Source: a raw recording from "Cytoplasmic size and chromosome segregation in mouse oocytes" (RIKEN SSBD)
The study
The authors artificially halve or double the cytoplasm of mouse oocytes, film controls alongside, and ask whether cytoplasmic size affects the acentrosomal spindle and chromosome segregation in meiosis I.

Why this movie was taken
It is one of many raw recordings made to compare oocytes of different cytoplasmic size. Whether this oocyte is halved, doubled or a control was not recorded, nor was its stage at the first frame. Left panel: confocal fluorescence, a maximum projection of 11 planes 4 µm apart. The archive names no markers: green (EGFP channel) is probably spindle microtubules and magenta (mCherry channel) probably chromosomes, both inferred. Right panel: transmitted light, middle plane only. The field is 53 µm wide. 200 frames, about 5.04 min apart, from 0 to 1003 min; 22 are missing and black. Jumps of the whole field are probably the microscope re-centring on the chromosomes. Images are smoothed, gamma 0.8, with one fixed contrast per channel, so a weak channel can show mostly background; bleaching is uncorrected. Depth is lost in the projection.

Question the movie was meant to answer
How do the spindle and chromosomes behave over time in this oocyte, and, across the collection, does this depend on cytoplasmic size?

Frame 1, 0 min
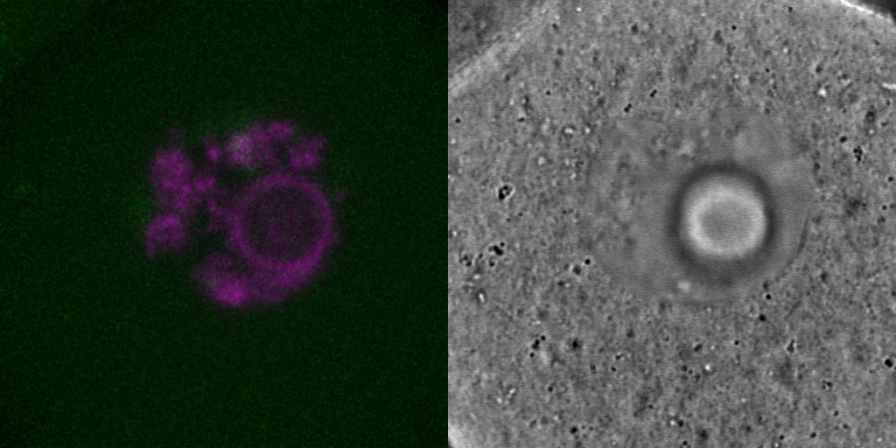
This is a mouse oocyte still in prophase I arrest, or just leaving it, with its large nucleus, the germinal vesicle, apparently intact. In transmitted light the nucleus is a smooth, granule-free area about 25 µm across with a prominent nucleolus, and its rim is clearest on one side. The probable chromosome marker shows chromatin ringing the nucleolus and gathered in clumps elsewhere in the nucleus. In other work, a ring like this marks fully grown, transcriptionally silent oocytes that are competent to mature. The probable microtubule signal is dim and diffuse in the cytoplasm and about 15% weaker inside the nucleus, as expected if the envelope still excludes tubulin. No spindle is visible. One distinct patch of this signal, about twice as bright as the cytoplasm, and a weaker second patch lie at the nuclear edge. They are probably acentriolar microtubule-organising centres, which gather on the nucleus in other mouse oocytes, although the marker's identity is itself inferred.

Normally, rising CDK1 activity breaks down the envelope and condenses the bivalents. Without centrioles, many acentriolar organising centres and chromatin-driven nucleation build a microtubule ball that becomes bipolar. The bivalents align, and the spindle moves to the cortex. APC/C then triggers homologue separation and polar body extrusion.

The study asks whether cytoplasmic volume alters this, perhaps by diluting nuclear factors that support spindle assembly and checkpoint signalling. This oocyte's size class is unknown.

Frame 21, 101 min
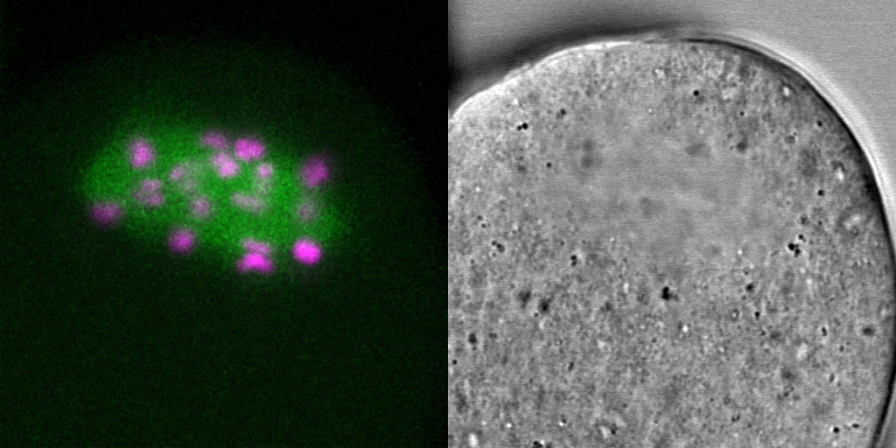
The oocyte has left arrest and built a bipolar, still unaligned meiosis I spindle. The nucleus still excludes the microtubule marker at 10 min; by 15 min that difference is lost and the nucleolus and smooth nuclear outline are gone, so the envelope breaks down between these times, presumably driven by CDK1. The chromatin draws together into a tight cluster by 35 min, its densest part probably the former perinucleolar chromatin.

Microtubule assembly starts from discrete sites. Three or more patches of microtubule signal sit around the nucleus at 5–10 min and move inward with the chromatin through 25 min. By 35 min they have merged into one mass about 18 µm across among the chromosomes. By 66 min it is a slightly elongated ball about 20 by 15 µm, with separate bivalents mostly around its outside. The patches are probably acentriolar organising centres, which in other mouse oocytes fragment and are redistributed to form the poles (PMC4501430). Chromatin probably adds nucleation, but a Ran-GTP gradient need not be the driver: in other work altering it blocks meiosis II spindle assembly, not meiosis I (PMC2556383).

The ball then stretches quickly, reaching roughly 30 µm by 91–101 min, with broad ends. Motors such as kinesin-5 probably slide antiparallel microtubules apart. Bivalents spread along the elongating spindle, some near its ends, with no metaphase plate. This is prometaphase: in other mouse oocytes too, bipolarity precedes stable kinetochore attachment and alignment.

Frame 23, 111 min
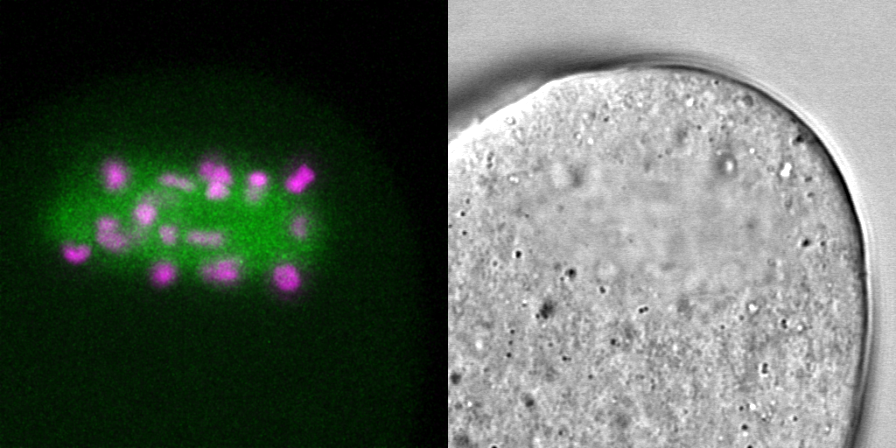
The oocyte is still in prometaphase I, and its spindle is changing slowly now: bipolarity is established but chromosome alignment is not. The spindle gains perhaps 2 µm in length, to about 33 µm, far less than during the preceding rapid stretch, and part of that could come from a small change in tilt. Its ends stay broad, with no focused poles.

The bivalents keep roughly the same order along the spindle, many lying along its outer edges and several still near both ends, so no plate is forming. Some change orientation: one in the interior stays rod-like along the spindle axis, about 4–5 µm long, and a second axial rod is visible by 111 min. They may be coming under tension from opposite poles, but shape alone cannot prove biorientation. In other mouse oocytes, repeated attachment correction precedes stable alignment.

The spindle shows no clear approach to the cortex; its shift in the field is mostly shared with the whole oocyte.

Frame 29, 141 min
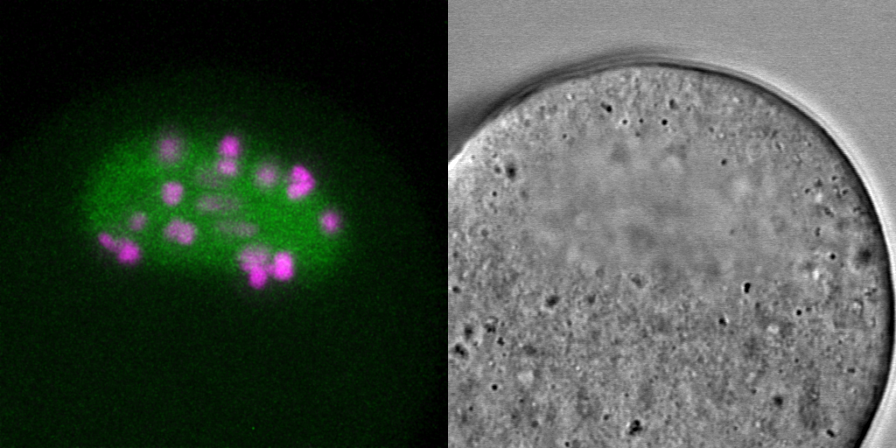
The oocyte remains in prometaphase I, and its bivalents are starting to reorganise within a spindle that has stopped lengthening. The spindle stays about 31–33 µm long with broad ends, so outward sliding is probably now balanced by opposing forces, although tilt could hide small changes.

Near mid-spindle, about three bivalents lie side by side as rods along the spindle axis by 136 min, and they are still faintly visible at 141 min. Opposite poles are probably pulling on their homologues, which would make them early candidates for biorientation.

Others lag behind. Several still hug the spindle's edges, and a few remain near each end. One bright bivalent near an end comes to lie beside a neighbour farther inward between about 131 and 141 min. That may be congression by kinetochore attachments or chromosome-arm motors, but the spindle axis also turns slightly, exaggerating the apparent movement. There is still no plate and no clear migration toward the cortex.

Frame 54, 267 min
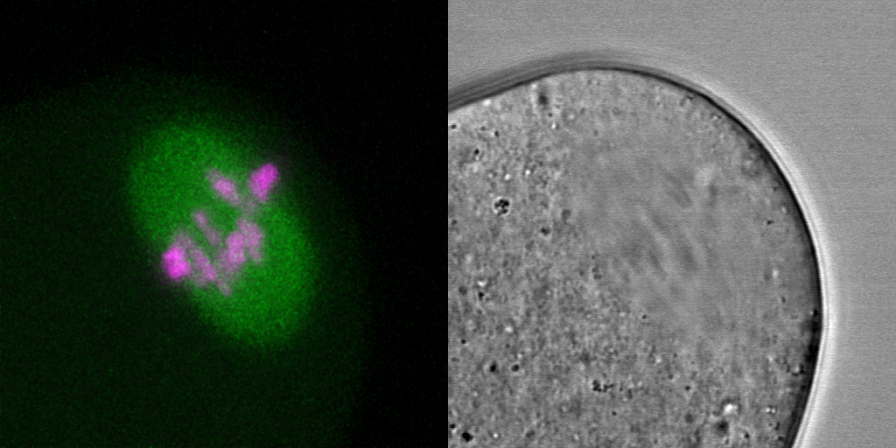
The oocyte has brought its bivalents from along the whole spindle to mid-spindle, moving from prometaphase toward metaphase I. Bivalents still lie near both ends at 161 min, when they occupy about 21 µm of the spindle's length; most are central by 181 min, with a few laggards, and form a loose transverse band about 10 µm deep by 202 min. This supports the earlier suggestion of congression, since a turning spindle could not by itself clear both ends.

The band does not simply tighten. It spreads to about 14 µm at 227–247 min, partly because it lies obliquely across the spindle, then narrows to about 11 µm. By 267 min several bivalents are rods parallel to the spindle axis, also seen as streaks in transmitted light, so their homologues are probably biorienting and stretching under opposed kinetochore pulls. The band remains uneven, and no homologue separation is visible, consistent with cohesin still holding homologues together and APC/C not yet fully active.

As the bivalents congress, the spindle becomes shorter and stouter. It shortens from about 35 to 30 µm between 161 and 267 min and is 2–3 µm wider than before congression, with blunt ends. Changing forces on the bivalents or microtubules could cause this; tilt could account for some of the shortening but not the added width. It turns by roughly 45° but lies broadside to the nearby cortex, without clear pole-first migration; rotation of the whole oocyte may contribute.

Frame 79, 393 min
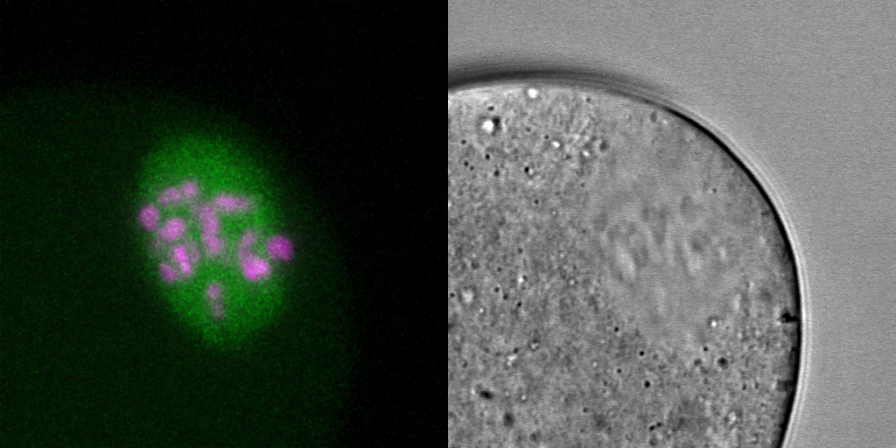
The oocyte reaches its tightest metaphase I alignment and then appears to lose it. The bivalents occupy about 10 µm along the spindle axis at 287 min and gather into a compact plate about 6–7 µm deep at 318–323 min, little more than the length of one stretched bivalent. The band then widens gradually to about 8 µm at 333–343 min and 9 µm at 353 min. At that point one rod, about 5 µm long, projects toward a pole.

By 393 min the bivalents look spread over about 14 µm of the spindle's middle, while its length falls from about 29 to 26 µm. A spindle tilt of roughly 30° would explain much of both, because a wide plate seen obliquely fans out in projection. A real loss of alignment remains possible. The bivalent nearest one pole, now a pair of lobes, is the better candidate for genuine misalignment if it is the one that already protruded at 353 min.

No two chromosome sets have separated and no polar body forms, so homologues are probably still joined. In other mouse oocytes, a few unaligned bivalents do not reliably block APC/C activation. The spindle still lies near the cortex without a clear pole-first approach.

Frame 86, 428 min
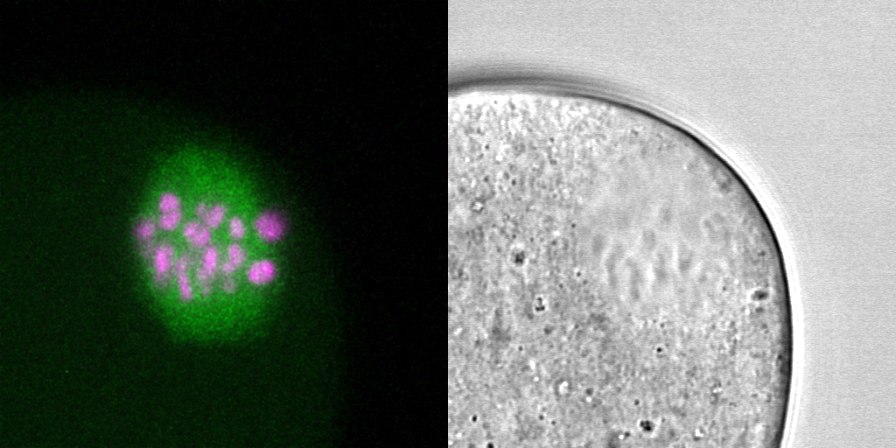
The oocyte remains in a metaphase-like meiosis I state, and its spindle probably tips steeply toward an end-on view and then slightly back. Its outline shortens from about 26 to 23 µm by 403–413 min, most of it within five to ten minutes, and stays oval, about 17 µm wide, while the bivalents spread across a disc, many appearing as round dots. An unchanged spindle tilted by roughly 50° would look like this. By 428 min the outline is only slightly longer, about 24 µm, but the bivalents draw into a band about 11 µm deep, down from 15, with several axial rods. This return supports the earlier tilt explanation over collapse or lost alignment, though some real shortening is possible.

About 20 bodies can be distinguished in the oblique view, close to the 20 bivalents of a mouse oocyte and so consistent with intact homologue pairs, although overlap makes the count approximate.

The bivalent flagged near one pole lies with the others by 403 min; congression or the changing tilt could explain this. Two large, compact bivalents stay at the spindle's cortical flank, one apparently beyond the dense microtubules, showing no obvious stretch. Depth hides whether either pole approaches the cortex.

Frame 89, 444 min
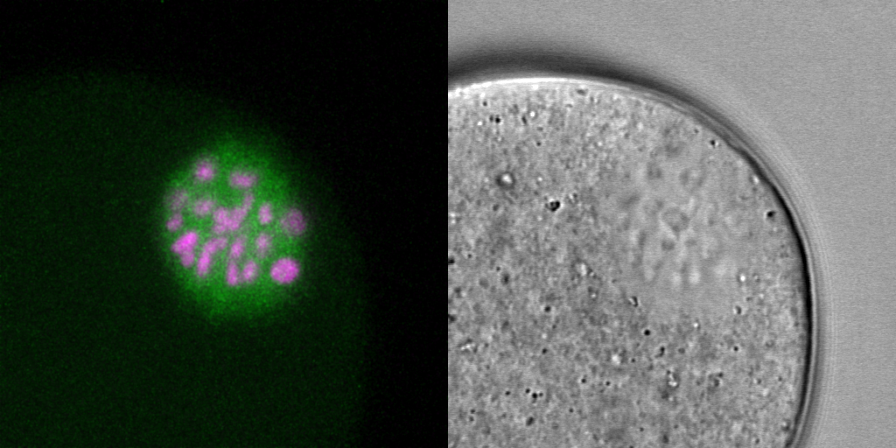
The oocyte's bivalents remain joined in metaphase I, and the spindle probably tips back toward end-on, so the partial return seen by 428 min was brief. The bivalents spread from a band about 12 µm deep to a disc about 15 µm across, mostly by 433 min, while the spindle's outline shortens slightly, from about 24 to 22 µm. The near-simultaneous spread suits rocking of the spindle, or rolling of the whole oocyte, better than individual bivalents losing attachment. Real loosening of the plate remains possible.

Bivalent shapes become easier to read: round bodies, short rods and, at 438 min, one with a hollow centre, perhaps a ring bivalent held by two crossovers. About 16–18 bodies are distinguishable, with no paired sets moving apart.

The two compact bivalents keep their place at the cortical flank. The one that seemed to lie outside the dense microtubules now lies at their edge, so its apparent exclusion may have partly reflected viewing angle. Its dimming could be a change of depth.

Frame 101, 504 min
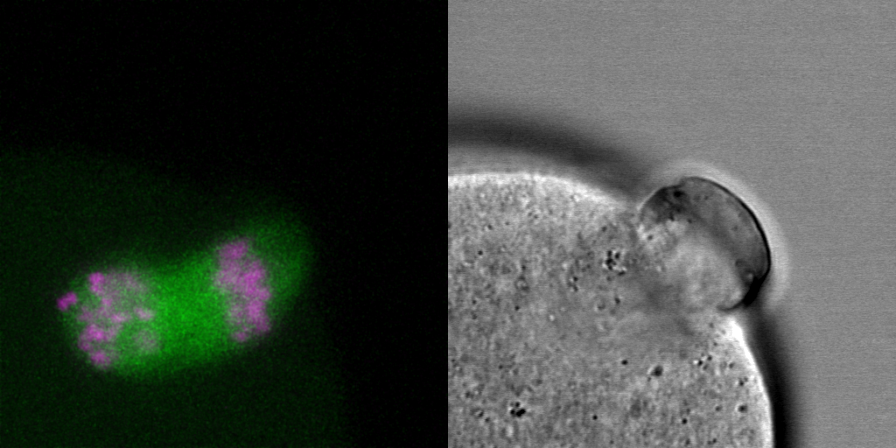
The oocyte has entered anaphase I and begun extruding its first polar body. Through 484 min the bivalents stay joined in the near end-on spindle, spread over a disc, with the large flank bivalent still at its edge. At 499 min the chromosomes have split into smaller bodies, about 30 distinguishable where 15–20 could be seen just before. They form two adjoining groups in a spindle that has lengthened from about 23 to 26 µm, while the cortex is still smooth. By 504 min the two sets lie about 16 µm apart. Homologues therefore start to part between 484 and 499 min and move apart within minutes. This abruptness suggests that APC/C destroyed securin and cyclin B1, freeing separase to cut arm cohesin.

Dense microtubules fill the zone between the sets, where a central spindle probably pushes them apart and guides cytokinesis. No chromosome clearly lags there. The inner set is looser, with one body at its poleward edge, and the sets cannot be counted.

By 504 min a smooth, granule-poor bulge about 15 µm wide has risen from the cortex, with the outer set inside it. In other mouse oocytes, falling CDK1 activity triggers actin-driven spindle migration after anaphase onset, which makes the cortex protrude (PMC6168559); a similar push would fit this sequence, though a turn of the oocyte may also bring the bulge into view. Its neck remains wide, so cytokinesis is incomplete.

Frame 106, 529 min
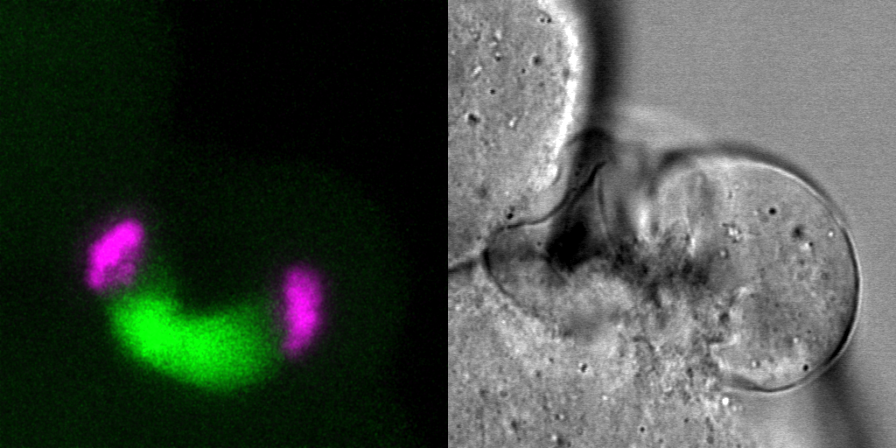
The oocyte completes most of its anaphase I separation and reshapes its surface around both chromosome sets. They move from about 16 to 23–24 µm apart by 524 min, then separate no further by 529 min. Each compacts into a dense bar; the formerly loose inner set gathers its outlying bodies, and no chromosome remains in the midzone.

Microtubules withdraw from the chromosomes into a brighter, arched central spindle. Falling CDK1 activity probably favours bundling of antiparallel microtubules there, though a change in depth could add brightness.

The inner set approaches the cortex by 514 min, and by 524 min a protrusion covers each set, with a cleft between them on the arch's concave side. Ran-GTP from each set probably remodels cortical actin, while furrowing may bend the spindle. The earlier picture of a single bulge over the outer set now looks too simple, as both ends approach the surface.

The outer bulge swells from about 15 to 25 µm, taking in granular cytoplasm, so the division could produce an unusually large polar body. Closure is not visible. The granular mass beside it is probably the neighbouring oocyte that pressed against this one during the first 100 min or so, although another lobe of this oocyte cannot be excluded.

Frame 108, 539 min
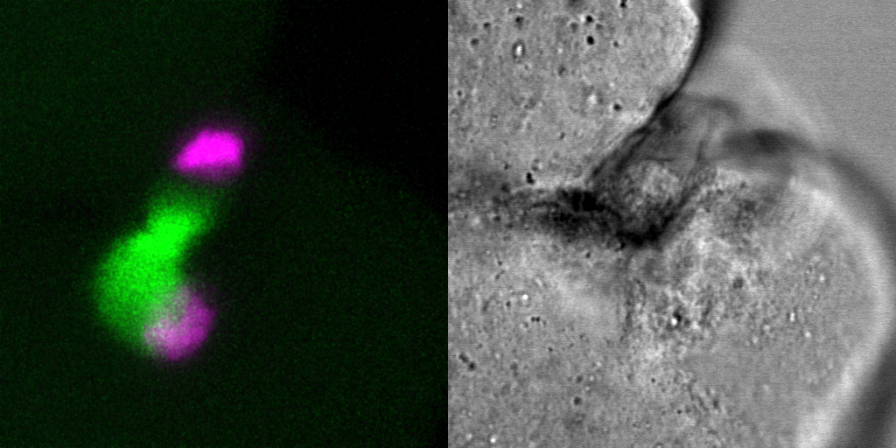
The oocyte is now in late anaphase or telophase I, with cytokinesis pinching the central spindle unevenly. Its microtubule bundle develops a bright waist, roughly 6 µm wide, nearer one chromosome set, with a broader body about 11–12 µm across on the other side. The waist lies close to the dark cleft around the small, granule-poor protrusion, so an actomyosin ring is probably compressing antiparallel microtubules there toward a future midbody. Closure is still not shown.

The whole arch turns by roughly 80–90°, but its concave side lets the sets be followed. The set previously called inner is the compact one in the small protrusion. The other lies in the broad lobe, which now appears continuous with the main cytoplasm. This corrects the earlier reading: the small protrusion is the likelier polar body, and the oversized bulge may have been a temporary cortical deformation.

The retained set looks dimmer and cup-shaped beside the microtubules, and the sets appear 21 rather than 23 µm apart; tilt and depth probably explain this better than chromosomes moving back.

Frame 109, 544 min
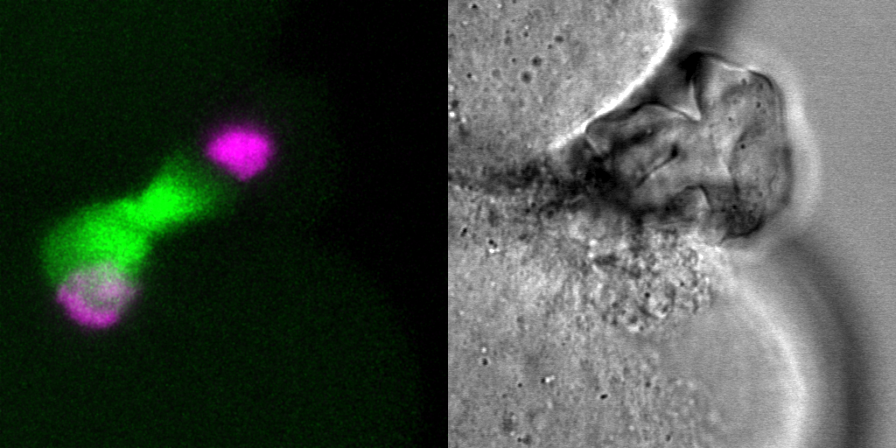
The oocyte is continuing through late anaphase or telophase I; its furrow does not measurably tighten, but the polar body is now easier to see. The microtubule bundle becomes a lopsided hourglass. Its waist stays about 5–6 µm wide and lies at the base of the folded, granule-poor protrusion, as expected if an actomyosin ring is packing overlapping microtubules toward a midbody. A fainter cone flares from the bright waist toward the outer set, so the connection remains open.

The outer set lies within this protrusion and the other in granular cytoplasm, supporting the corrected polar body assignment. The protrusion spans about 20–24 µm, so "small" was misleading; rotation or refocusing probably revealed more of it, rather than growth in 5 min. Its creases suggest buckled, slack membrane.

The arch turns and straightens as the sets' separation goes from about 21 to 24 µm, probably mostly tilt undone. The retained chromosomes form a cup or ring around microtubule ends, while the polar set stays compact.

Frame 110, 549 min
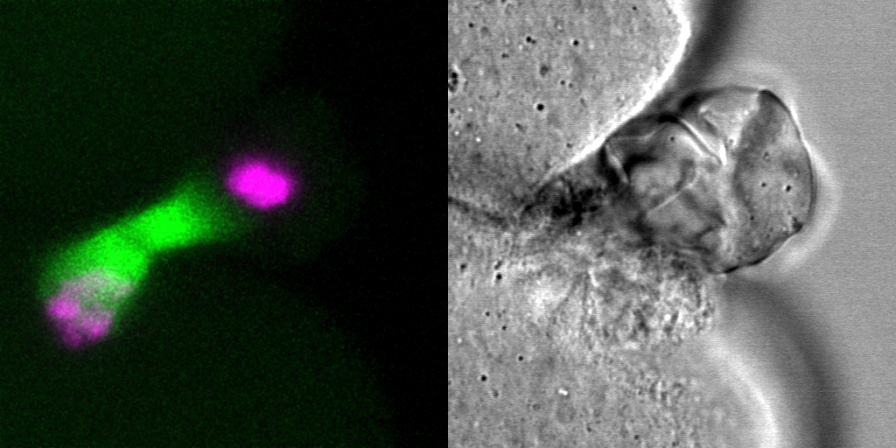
The oocyte remains in telophase I, and its central spindle straightens and draws out, but the furrow does not measurably tighten. The chromosome sets go from about 24 to 26 µm apart. Residual microtubule sliding could contribute, though untilting may explain all of it, since the axis also turns by roughly 10°. The broad, retained half of the bundle slims while the waist stays about 5–6 µm wide, so the hourglass evens out and closure is still not shown. A dimmer seam crosses the waist. It is probably the antiparallel overlap, where some microtubule reporters are excluded.

The retained set opens from a cup into a lumpy ring around microtubule ends, with clumps of chromosomes partly resolved, while the polar set stays compact. The polar body looks rounder and less creased, perhaps because its membrane is tightening, or because the focal plane changed.

A thin boundary now separates the neighbouring granular mass from the cytoplasm holding the retained set, favouring a separate oocyte, although a deep cleft between lobes remains possible.

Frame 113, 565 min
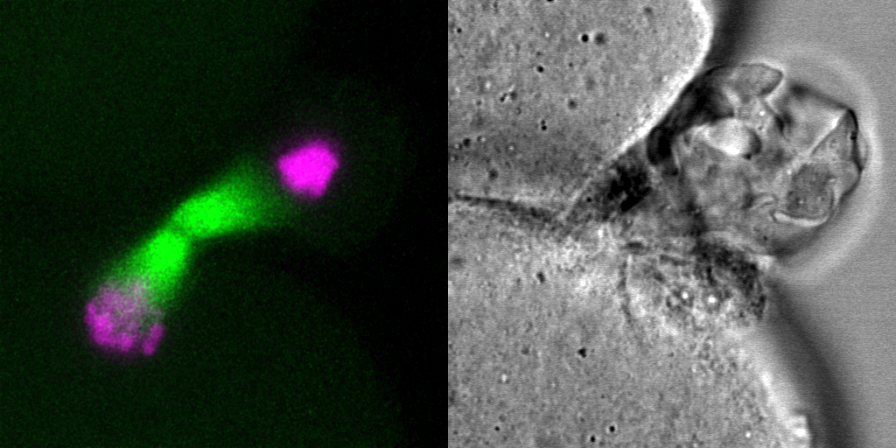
The oocyte is advancing through telophase I, and its furrow now tightens measurably. The waist of the central spindle narrows from roughly 5 to 4 µm, with indentations on both sides. The narrowest point now coincides with the dim seam, supporting the idea of antiparallel overlap compacting into a midbody. Microtubules still bridge it, so abscission is not shown.

The chromosome sets go from about 25 to 28 µm apart, at a steady pace of roughly 0.2 µm per minute. Residual sliding is possible, but tilt could contribute. The retained half of the bundle slims and dims near its chromosomes, probably as microtubules there depolymerise while those at the midzone persist.

The retained set loosens into separate bodies, including a rod about 3–4 µm long at its edge. Such condensed chromosomes fit direct passage toward meiosis II without an interphase. The rod lies beside the set, not in the midzone, so it is not an evident laggard.

The polar set stays compact. Its surrounding polar body becomes strongly folded again, weakening the earlier suggestion that its membrane was tightening.

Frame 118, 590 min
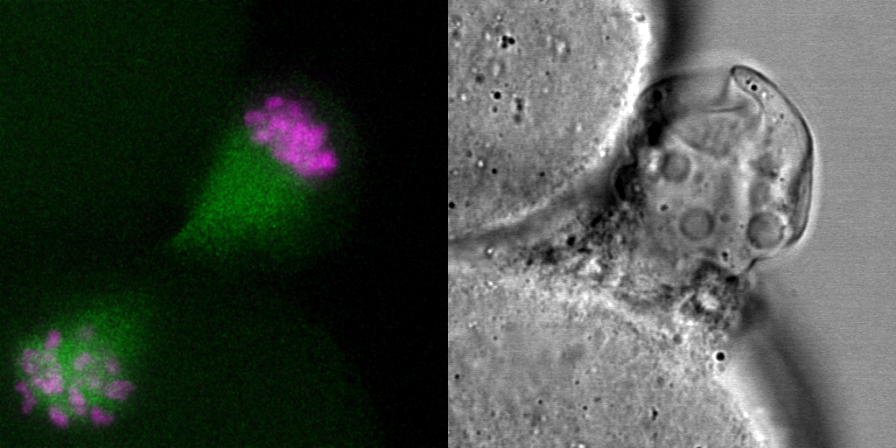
The oocyte breaks the microtubule link between its two chromosome sets, a late step in finishing the first division. The waist tightens from about 4 to 2 µm by 580 min, and by 585 min the bundle has split into two tapered halves about 4–5 µm apart, a gap that widens. A contractile ring probably drove the final narrowing, with microtubules lost from the overlap. Membrane abscission is not resolved, and a thin bridge could remain.

The sets part slowly from about 28 to 31 µm before the break, then reach about 39 µm by 590 min. Midzone sliding cannot explain this later movement; the untethered sets and rolling of the polar body or oocyte are likelier.

Both halves dim and broaden, probably through microtubule disassembly and redistribution as the meiosis I spindle is dismantled. About 15–18 condensed bodies spread among the retained microtubules, compatible with 20 overlapping dyads re-entering M phase. The polar set also loosens into separate, still condensed bodies. The polar body smooths and shows round, vacuole-like structures of unknown nature.

